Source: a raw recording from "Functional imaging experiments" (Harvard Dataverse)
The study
Two-photon imaging of one mushroom body output neuron type (MBON03, MBON04 or MBON22) in each of 27 tethered Drosophila. Each fly has five 5-minute trials; housing and the introduction of a freely moving second fly differ between groups.

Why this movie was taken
One recording of many, not chosen for what it shows. It is epoch 2 of 5 (file label "before"), about 7 min after epoch 1 began; epoch 1 is this fly's control. The adult female is head-fixed on an air-supported ball, inferred from "iso-alone" to be single-housed and never given a second fly. There is no timed stimulus; walking is not shown. MBON04 neurites express GCaMP6s and tdTomato. Three panels of one field: top, green, GCaMP6s (calcium); middle, GCaMP6s dF/F, black (0 or less) through purple and orange to pale yellow (1 or more), F0 being each pixel's 20th percentile, with dim pixels damped; bottom, magenta, tdTomato (calcium-insensitive structure). Single plane, 0.311 µm/pixel, orientation unknown; 300 frames 1.00 s apart, each the mean of 8 raw frames. Aligned on tdTomato, smoothed, exposed edges filled by reflection. Focal drift, deformation and bleaching are uncorrected, so changes shared with tdTomato may not be calcium. The authors excluded the first minute because laser onset appeared to affect fluorescence.

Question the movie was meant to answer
How, if at all, does MBON04 calcium vary over five minutes in a fly that is alone?

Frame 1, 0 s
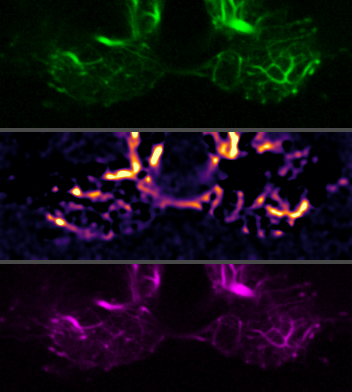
MBON04 is a mushroom body output neuron; in other work it is the glutamatergic β'2mp-bilateral type, one cell per hemisphere, with sparse dendrites in the β'2mp compartment of the medial lobes and dense axons to both sides [PMC4273437]. The dendrites take Kenyon cell input at synapses that dopamine neurons can retune. Activating a driver that labels it with two related glutamatergic types promoted avoidance [PMC4273436], so that effect is not its alone. Here the two sides each carry a fine, branched arbor with thicker neurites and small swellings, joined by a thin process crossing the midline. The density of both arbors would suit axon, but this single plane does not say which branches are dendrite. With no second fly and no timed stimulus, the epoch asks how far calcium drifts or fluctuates on its own, through spontaneous input, internal state or unseen walking.

At the start, GCaMP6s sits well above its low reference level in the midline process, several thick neurites and scattered branches on both sides, while the brightest swelling and much of the surrounding arbor are near or below it. Calcium may be elevated, but this patchiness also suits a slightly different focal plane or tissue deformation, since tdTomato marks the same bright structures. Laser onset could contribute too, so one frame cannot establish activity.

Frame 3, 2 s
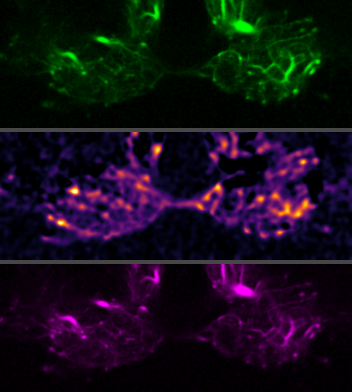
Most of the change over these two seconds is probably brain tissue moving through the focal plane, with a possible modest calcium elevation in MBON04's fine branches underneath. The strongest GCaMP6s excesses, in the vertical neurites and the thick process leading into one arbor, shrink sharply within the first second. TdTomato loses or reshapes the same segments, and the midline process dims in both markers, so these falls need not mean that calcium was cleared. This favours the focal explanation for the patchiness at 0 s.

As those segments leave focus, the fine arbors on both sides go from patchy to a more even, moderate GCaMP6s elevation, first on one side and then more fully on the other. TdTomato shows no equally clear brightening of the fine mesh, which leaves room for shared spontaneous input or a raised tone in the cell. Different branches entering the plane, or the laser-onset effect, could produce the same spread, so a calcium rise is not established.

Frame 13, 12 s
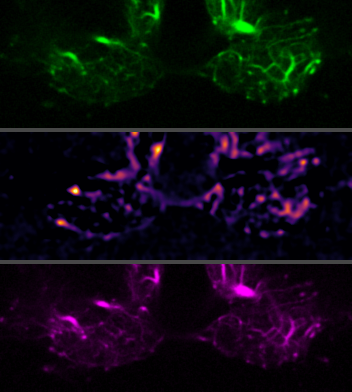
MBON04's GCaMP6s mostly settles over these ten seconds, and no separate calcium event stands out. The fine mesh of both arbors weakens steadily rather than all at once, by about 17% relative to tdTomato on the side opposite the large swelling and about 11% beside it, where it also fades later. The cell may be relaxing from a raised calcium level, but the two arbors have been falling almost since scanning began, which favours settling after laser onset. In other epochs of this fly both markers also start high and drop within about ten seconds, partly with a change of plane.

The midline process and thicker neurites follow a different course: they dip around 5 s, recover on both sides by 6-10 s, then dim together by 12 s. TdTomato in the midline process dips, recovers and fades at the same times, so these swings mark small depth shifts rather than calcium entering and clearing.

The same few hot segments persist throughout, probably reflecting branch position more than local activity.

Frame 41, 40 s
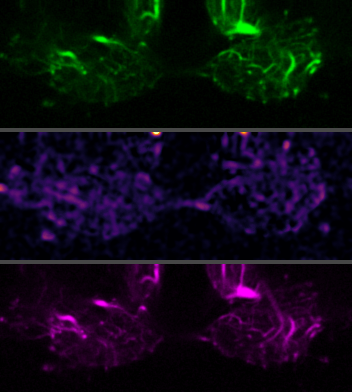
MBON04 probably undergoes two real calcium rises here, the first clear and the second overlapping a shift in the imaged plane. GCaMP6s in the fine mesh keeps falling to a low at 18-20 s, then climbs within about four seconds by roughly a third, relative to tdTomato, in the arbor opposite the large swelling. The arbor beside the swelling rises less and peaks a few seconds later, near 27 s. Both fall back by 33 s. TdTomato in the mesh stays flat, so a focal change or laser-power drift explains this swing poorly. The midline process and thick neurites rise too, but tdTomato brightens there at the same moment, so their share is mixed. Slow spontaneous input from Kenyon cells, dopaminergic modulation or unseen walking could drive it; the frames cannot separate these.

From 36 s the mesh on both sides climbs again. At 39 s the midline process and thick neurites flare as the plane jumps, and at 40 s those hot segments are largely gone as tdTomato reshapes the swelling and some thick branches, supporting branch position as their cause. The mesh elevation is similar on either side of that jump, which favours a calcium component in the diffuse rise at 40 s.

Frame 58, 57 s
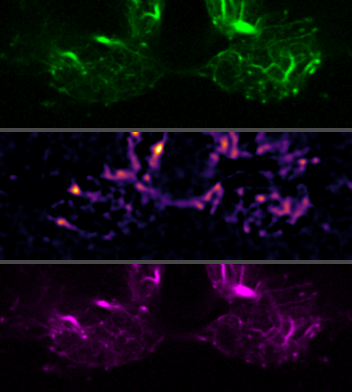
MBON04 shows only small calcium fluctuations over these 17 seconds, and the largest change, at the end, is mainly a shift in depth. The mild elevation across both arbors at 40 s fades by 43 s and returns on both sides at 45-46 s, by roughly 7% relative to tdTomato, then fades again. TdTomato's mesh does not brighten with it, so a brief shared input is possible. GCaMP6s is then low to mild in most branches through 51-54 s, so any ongoing spontaneous input is weak.

At 57 s GCaMP6s is well above its low reference in the midline process, vertical neurites and scattered thick segments on both sides, while other branches fall to or below it. TdTomato changes too: a long oblique branch fades, the large swelling tilts and the midline process brightens. Several of the same hot spots appeared faintly at 43 and 47 s, as expected if the plane repeatedly revisits one depth. A small calcium rise in the mesh beside the swelling may be hidden within this jump.

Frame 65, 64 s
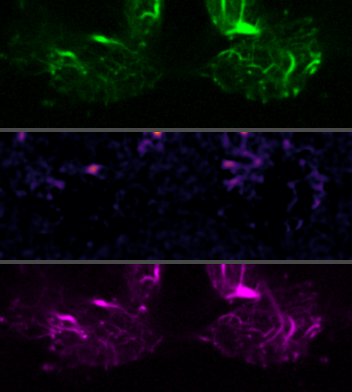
MBON04's calcium probably ebbs gradually in both arbors here, beneath a much more abrupt movement of the tissue. From 57 to 60 s the raised GCaMP6s pattern holds in the midline process, the vertical neurites and scattered branches of both arbors. It collapses by 62 s, but tdTomato in the midline process fades and the oblique branch returns over the same seconds, so the collapse of those thick segments is mostly a return of depth. At 63 s a vertical neurite regains some excess as tdTomato moves back toward its earlier form, again as depth would predict.

The fine mesh tells a slower story. Relative to tdTomato it slips by roughly 10-15% on both sides between 60 and 64 s, continuing through the back-and-forth of the plane, while tdTomato's own mesh does not dim. A shared input or tone that wanes over several seconds would fit.

By 64 s GCaMP6s is near or below its low reference almost everywhere. The remaining patches beside the large swelling arrive as tdTomato shows it broadened and the oblique branch sharper, so they probably reflect another depth shift.

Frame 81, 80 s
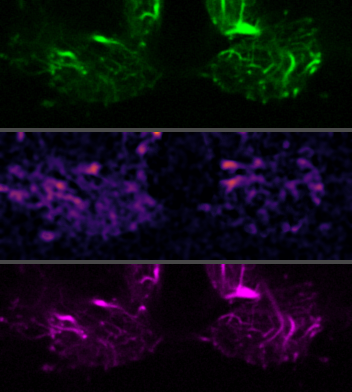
MBON04 calcium probably rises locally here, first in one arbor and then mainly in the other, rather than throughout the neuron at once. GCaMP6s stays low in the mesh through 69 s. At 70 s the plane jumps for about a second: the midline process and vertical neurites flare, and tdTomato brightens in the same process. With the plane back at 71 s, the fine mesh beside the large swelling is raised, by about 15% relative to tdTomato, while the opposite mesh is raised less and soon empties. The first arbor stays partly raised to 76 s and weakens at 77 s. The opposite mesh then climbs by nearly 30% between 77 and 79 s and fills broadly at 80 s, while the first arbor changes little and the midline process is low.

TdTomato shows much the same branches and plane when each arbor leads and no matching brightening, so depth explains this hand-over poorly. Side-specific synaptic input or modulation could produce it, though tissue tilt could still contribute. The paired hot spots beside the swelling and the one on the opposite thick neurite recur at 64, 75 and 80 s despite different mesh signals, again favouring position for those.

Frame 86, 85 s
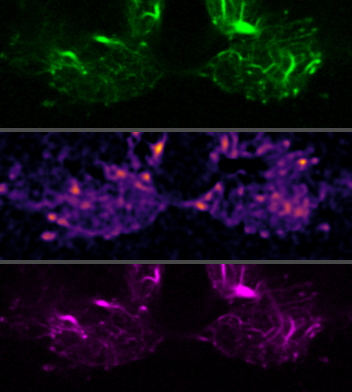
MBON04's calcium elevation spreads here from one arbor to both, probably as one continuing episode rather than a fresh start. The mesh opposite the large swelling, already raised at 80 s, strengthens at 81 s and dips at 82 s without returning to its earlier low. The arbor beside the swelling, only mildly raised until then, begins to climb at 83 s and keeps building to 85 s, by about 12% relative to tdTomato since 82 s, until the two sides are similar. A local input followed by a shared one would fit; so would activity in one cell reaching both sides through its bilateral axon.

TdTomato shows no matching brightening of the mesh, so the mesh rise is probably calcium. The midline process and vertical neurites rise with it from 83 s, but as tdTomato shows the swelling becoming more compact and the oblique branch fading, so their part is mixed. The hot spots beside the swelling weaken with this shift, again marking them as positional. Movement by the fly could displace the brain and drive the neuron together, but this is a guess because walking is not shown.

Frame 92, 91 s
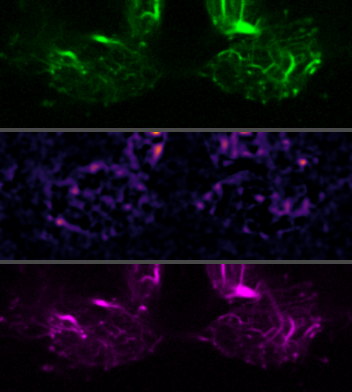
MBON04's cell-wide calcium elevation probably peaks and winds down here, as a shared input weakens over several seconds. GCaMP6s fills the fine mesh of both arbors most evenly at 86 s. The mesh opposite the large swelling then falls clearly by 88 s. The midline process stays raised through 88 s, and the mesh beside the swelling through 89 s, before both fade by 90 s. Input may taper, or clearance may differ between branches.

From 87 to 90 s tdTomato keeps nearly the same swelling shape and branch pattern while GCaMP6s falls, so depth now looks a weaker explanation than it did at 85 s. The peak itself may include a brief shift, because a vertical-neurite hot spot dims at 86 s and returns at 87 s. By 91 s both arbors are only mildly raised but have not returned to their level in the 64-69 s low.

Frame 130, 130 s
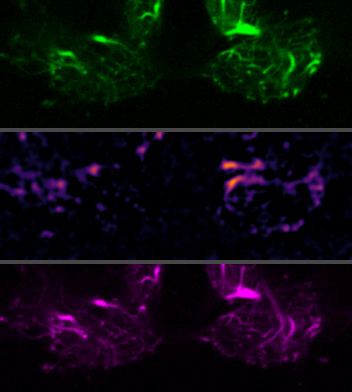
MBON04 probably holds a cell-wide calcium elevation for about ten seconds here, through a jump in the imaged plane. A mild elevation in both arbors' mesh at 98 s has faded by 101 s, with a small flicker mainly opposite the large swelling at 104 s. From about 106 s the mesh lifts again, first opposite the swelling, and by 111 s GCaMP6s fills it on both sides, while tdTomato keeps much the same branches as at 105 s. Shared spontaneous input or modulation would fit this better than a depth change.

At 112 s the midline process, vertical neurites and scattered thick segments turn hot within a second, as tdTomato brightens in the midline process, the swelling turns compact and the oblique branch fades. That step is positional. The mesh stays raised relative to tdTomato through it, so calcium is still elevated at 117 s. It then declines over several seconds.

By 124 s both meshes are mostly low and a strong paired signal has appeared beside the broadened swelling. The pair nearly vanishes at 125 s, as the plane flickers back, and returns by 128-130 s, so it marks an intermittent depth shift rather than local activity.

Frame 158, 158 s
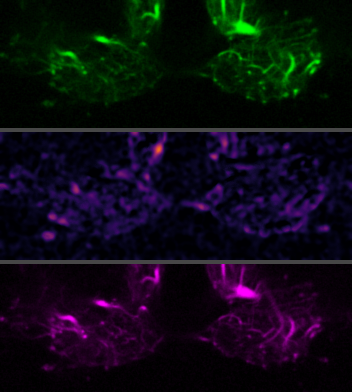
MBON04 probably enters a series of small, cell-wide calcium rises after a quiet spell, and these separate fairly well from tissue movement. GCaMP6s is low in both meshes from 131 to 144 s, the longest lull since the first minute. It lifts briefly on both sides at 147-149 s, sinks again, fills both arbors mildly at 153 s, subsides by 156 s and is mildly raised again at 158 s. Each rise is only about a tenth above the lull, relative to tdTomato. At 144 and 153 s tdTomato shows much the same broad swelling and branch pattern, so depth alone explains the added mesh signal poorly. Shared spontaneous input or modulation reaching both arbors would fit.

The plane itself flickers: the paired signal beside the swelling vanishes at 139, 146 and 151 s, and at 146 and 151 s the midline process and vertical neurites flare while the mesh is low. At 158 s the pair disappears and those neurites rise again, but this time the mesh is raised too. The mesh therefore follows its own course, which makes it the better calcium indicator.

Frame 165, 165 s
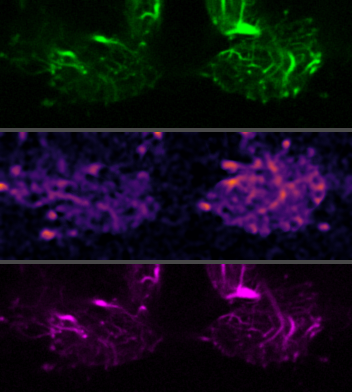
MBON04 calcium probably rises strongly here, earliest and most in the arbor beside the large swelling. The small rise at 158 s has weakened by 160 s, leaving both meshes only faintly raised. GCaMP6s then flickers up mainly beside the swelling at 161 s, weakens at 163 s, fills that arbor at 164 s and intensifies sharply by 165 s, when the opposite mesh also rises, but less.

TdTomato keeps nearly the same branches without comparable brightening, and the tissue between the arbors stays dark, so depth, laser drift or stray background explain this rise poorly. The signal at the swelling's edge is less reliable, since it precedes the mesh rise and the swelling widens slightly at 161 and 165 s.

The lopsided onset recalls 71 s, when the same arbor led. In other work each MBON04 sends axon to both sides, so activity in one cell should reach both arbors. Other output neurons synapse directly onto its axon, some of them concentrated on one part of the terminal [PMC7909955], and such local input, or dopaminergic modulation of one side's dendrites, could tilt the response. This is a guess. The midline process stays faint through the rise.

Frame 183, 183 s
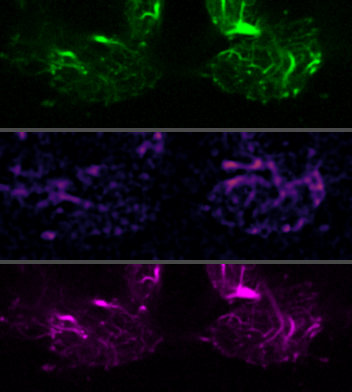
MBON04 probably fires a run of brief calcium elevations rather than one sustained rise, and its two arbors share them unequally. GCaMP6s falls from the strong 165 s peak by 167-168 s, rebounds in both meshes at 169 s and eases by 171 s. It fills the arbor beside the large swelling again at 173-175 s while the opposite mesh stays weaker, drops on both sides by 177 s, rises in both at 179-180 s, and is low again at 183 s. TdTomato in the mesh stays within a few percent throughout, and apart from a brief depth jump at 169 s the plane is fairly steady, so this is some of the best evidence so far for calcium changes within seconds.

The side bias differs between rises, nearly absent at 169 s and clear at 174 s, which suggests shared drive plus variable local input or modulation, though their source is unknown. The midline process rises with both meshes at 169 s, when the plane favours it, and more faintly at 180 s, when it does not; the second is better evidence that calcium reaches the crossing neurite. The pair beside the swelling is strongest at 173 s and stays high at 177 s as the mesh falls, so it remains a poor guide.

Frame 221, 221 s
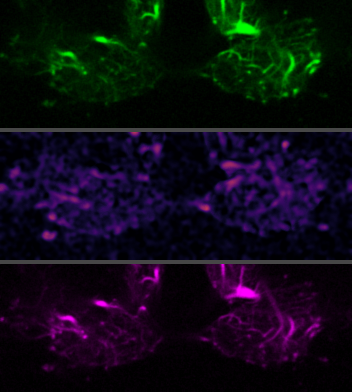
MBON04 probably continues its run of small calcium fluctuations, with the two arbors taking unequal shares. From the low at 183 s, GCaMP6s lifts first in the mesh opposite the large swelling at 189-190 s, drops out at 191 s, is raised on both sides at 193-195 s, and falls by 200 s. At 207-211 s the arbor beside the swelling leads while the opposite mesh stays weak. Both are very low at 215-217 s, then mildly and evenly raised at 219-221 s. TdTomato's mesh changes by only a few percent between these highs and lows, so the shifting side bias again suggests variable local input or modulation on top of shared drive.

The plane keeps flickering underneath. The pair beside the swelling is brightest at 197 and 204 s, and at 204 s tdTomato also brightens and shifts while the mesh does not rise relative to it, so that flare is positional. Around 200 s the plane swings the other way and the vertical neurites flare instead. The pair therefore follows depth and need not move with or against the mesh. The midline process rises at 206-207 s, again with a plane shift, and at 220 s together with both meshes on a nearer-average plane, so the later rise is the more likely calcium.

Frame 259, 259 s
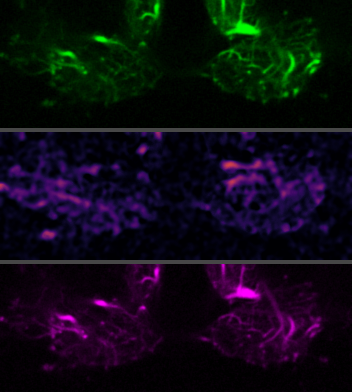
MBON04 probably produces two calcium rises here, both favouring the arbor opposite the large swelling. The first is mild, from 230 to 237 s, with that mesh clearly ahead of the one beside the swelling. Both are low again at 240 s. GCaMP6s then builds in both meshes from 241 s to a peak at 247-248 s, about 20% above the low relative to tdTomato, while tdTomato keeps nearly the same branches and the tissue outside stays dark. By 250-251 s it falls, faster beside the swelling. This reverses the 165 s bias, so neither arbor consistently leads, as variable local input or modulation on top of shared drive would predict.

Depth shifts bracket the large rise. At 227 and 253 s the same thick segments and upper neurites turn hot on both sides and the mesh beside the swelling looks emptier. Yet the opposite mesh, mostly empty at 227 s, stays filled at 253 s, and it stays filled at 255-256 s when the plane is back near its position at the peak. Calcium therefore probably lingers in that arbor after it has cleared beside the swelling. A brief rise in both meshes at 258 s has already weakened by 259 s.

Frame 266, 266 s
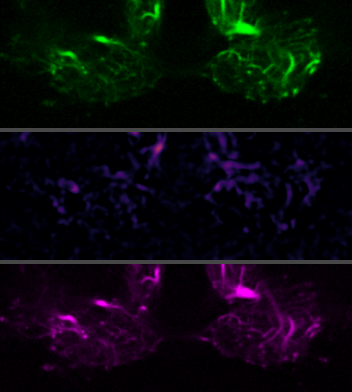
MBON04's mild elevation finishes winding down here, mostly in the arbor opposite the large swelling, while the imaged plane makes one of its largest excursions. At 260 s the same thick segments that turned hot at 227 and 253 s rise again on both sides. They weaken at 261 s, peak at 264 s and nearly vanish between 265 and 266 s. TdTomato moves with them: at 264 s the swelling is broad and flat, the oblique branch sharp and the mesh itself slightly brighter, and by 266 s the swelling is compact and the oblique branch faint. These segments therefore mark repositioned branches rather than input filling an arbor.

Relative to tdTomato, the mesh opposite the swelling slips by about 7% over these seconds, and the mesh beside it shows no lasting change. That suggests a little residual calcium clearing in the first arbor. The final bilateral drop is the plane returning, not a sudden loss of calcium.

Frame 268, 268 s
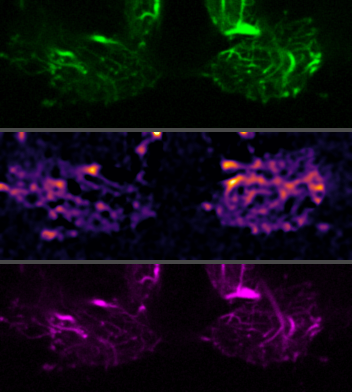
MBON04 probably starts a rapid, cell-wide calcium rise here, just after the tissue moves in depth. At 267 s GCaMP6s jumps mainly in the pair beside the large swelling, the branches just below it and the opposite thick neurite, while much of the fine mesh stays low. TdTomato shows the swelling broadening and flattening and the oblique branch sharpening, so this first step is largely positional.

By 268 s the fine mesh fills on both sides, within one second, by about 14% relative to tdTomato beside the swelling and about 8% opposite. The pair changes much less. TdTomato shows nearly the same swelling and branches at 267 and 268 s, so the second step is unlikely to be depth and favours added calcium from a shared input, with local input or modulation perhaps strengthening one side.

The order, movement then mesh calcium, would suit the fly's own movement both displacing the brain and driving MBON04, but this remains a guess.

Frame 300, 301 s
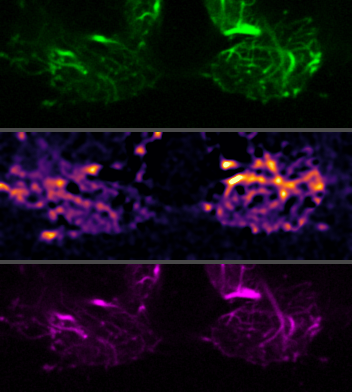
MBON04 probably spends the last half-minute in a run of brief, shared calcium rises from a raised level. GCaMP6s in both meshes peaks at 269-270 s and eases by 274 s, then rises again near 276, 281, 286-287, 290-293 and 301 s, with lows near 278, 285, 288 and 296 s. The arbor beside the large swelling is the higher one almost throughout. The plane also wobbles, and tdTomato brightens by a few percent with several of these peaks, so depth inflates some swings. Relative to tdTomato the mesh still swings by about a tenth, so shared input probably contributes.

The excess beside the swelling survives the lows. A lasting depth offset since 267 s could cause part of it, so this side bias is weaker evidence for local input. The pair there now brightens with the mesh, so calcium probably adds to its positional signal. The midline process is raised at 273 s, when the plane briefly returns.

Across five minutes, this lone fly's MBON04 probably fluctuates repeatedly over seconds, on top of a modest upward trend. In the last minute mesh GCaMP6s is about 7% above its level in the second minute while tdTomato is about 5% lower, so simple bleaching does not explain it. What drives either change remains unknown.

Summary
MBON04 gathers Kenyon cell input in the mushroom body and sends it to protocerebrum on both sides; in other work, it is glutamatergic, with sparse dendrites and dense bilateral axons [PMC4273437], and its inputs are tuned by dopamine. Here its calcium probably fluctuates over seconds without any timed stimulus. In the first minute, a swing peaks in both arbors at 24-27 s, but laser settling and depth shifts cloud this period. Later rises fill the fine mesh at 79-89, 107-119, 153, 165-180, 194, 220, 241-249 and 258 s, and repeatedly from 268 s to the end, separated by lows such as 64-69, 131-144, 183, 217 and 240 s. The arbors usually rise together (correlation about 0.8 with no lag at one-second resolution) but unequally: the one beside the large swelling leads at 71 and 165 s, the opposite one at 79 and 230-258 s. TdTomato shows the brain moving repeatedly through the focal plane. Most changes in the thick-branch hot spots, as at 0, 57, 130, 204 and 264 s, follow that movement.

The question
The movie answers partly. MBON04 calcium probably varies in this lone fly as irregular rises lasting a few seconds to about ten, mostly shared by both arbors and roughly 10-30% in size relative to tdTomato. The best evidence is 77-79, 163-183, 240-249 and 267-268 s, when mesh GCaMP6s changes while tdTomato's mesh and the plane change little. The 0, 57, 130 and 264 s patterns are poor evidence because structure changes too, and depth inflates some swings after 268 s. There is also a modest slow rise: mesh GCaMP6s is about 7% higher in the last minute than in the second, about 10% at matched planes, while tdTomato falls about 5%. Simple bleaching does not explain that, but it may not be calcium alone. Similar second-scale fluctuations appear in epochs 1 and 3 of this fly. The cause of the rises is not shown, and one fly without a comparison says nothing about an effect of isolation.

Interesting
First, the leading arbor changes, most sharply between 71-77 and 79-83 s, with the plane nearly the same. This could mean local input to one side's dendrites, dopaminergic modulation, or synapses made directly onto part of MBON04's axon, as other output neurons do in the connectome [PMC7909955]. I am fairly sure of the bias, less of its cause, because tilt or overlapping left and right cells could mimic it. Volumetric imaging of single labelled cells, with dopamine neurons or the presynaptic output neurons silenced, would test it.

Second, the midline process looks quiet during some strong mesh rises (111 and 165 s) yet joins others (180 and 220 s). This is weak evidence for compartmentalized calcium: the process is dim, its signal is damped in the dF/F display, and it leaves focus easily. Once depth is allowed for, it tends to rise with the mesh (correlation about 0.6), as activity carried across the midline would predict. Volumetric calcium and voltage imaging would settle it.

Third, some rises accompany or follow tissue movement (83-85 and 267-268 s), but over the whole epoch the size of plane shifts does not predict mesh changes within three seconds either way. Movement might sometimes recruit MBON04, but this movie does not show a general link. Aligning depth-corrected calcium to ball and proboscis tracking, with a calcium-insensitive GFP control, would test it.

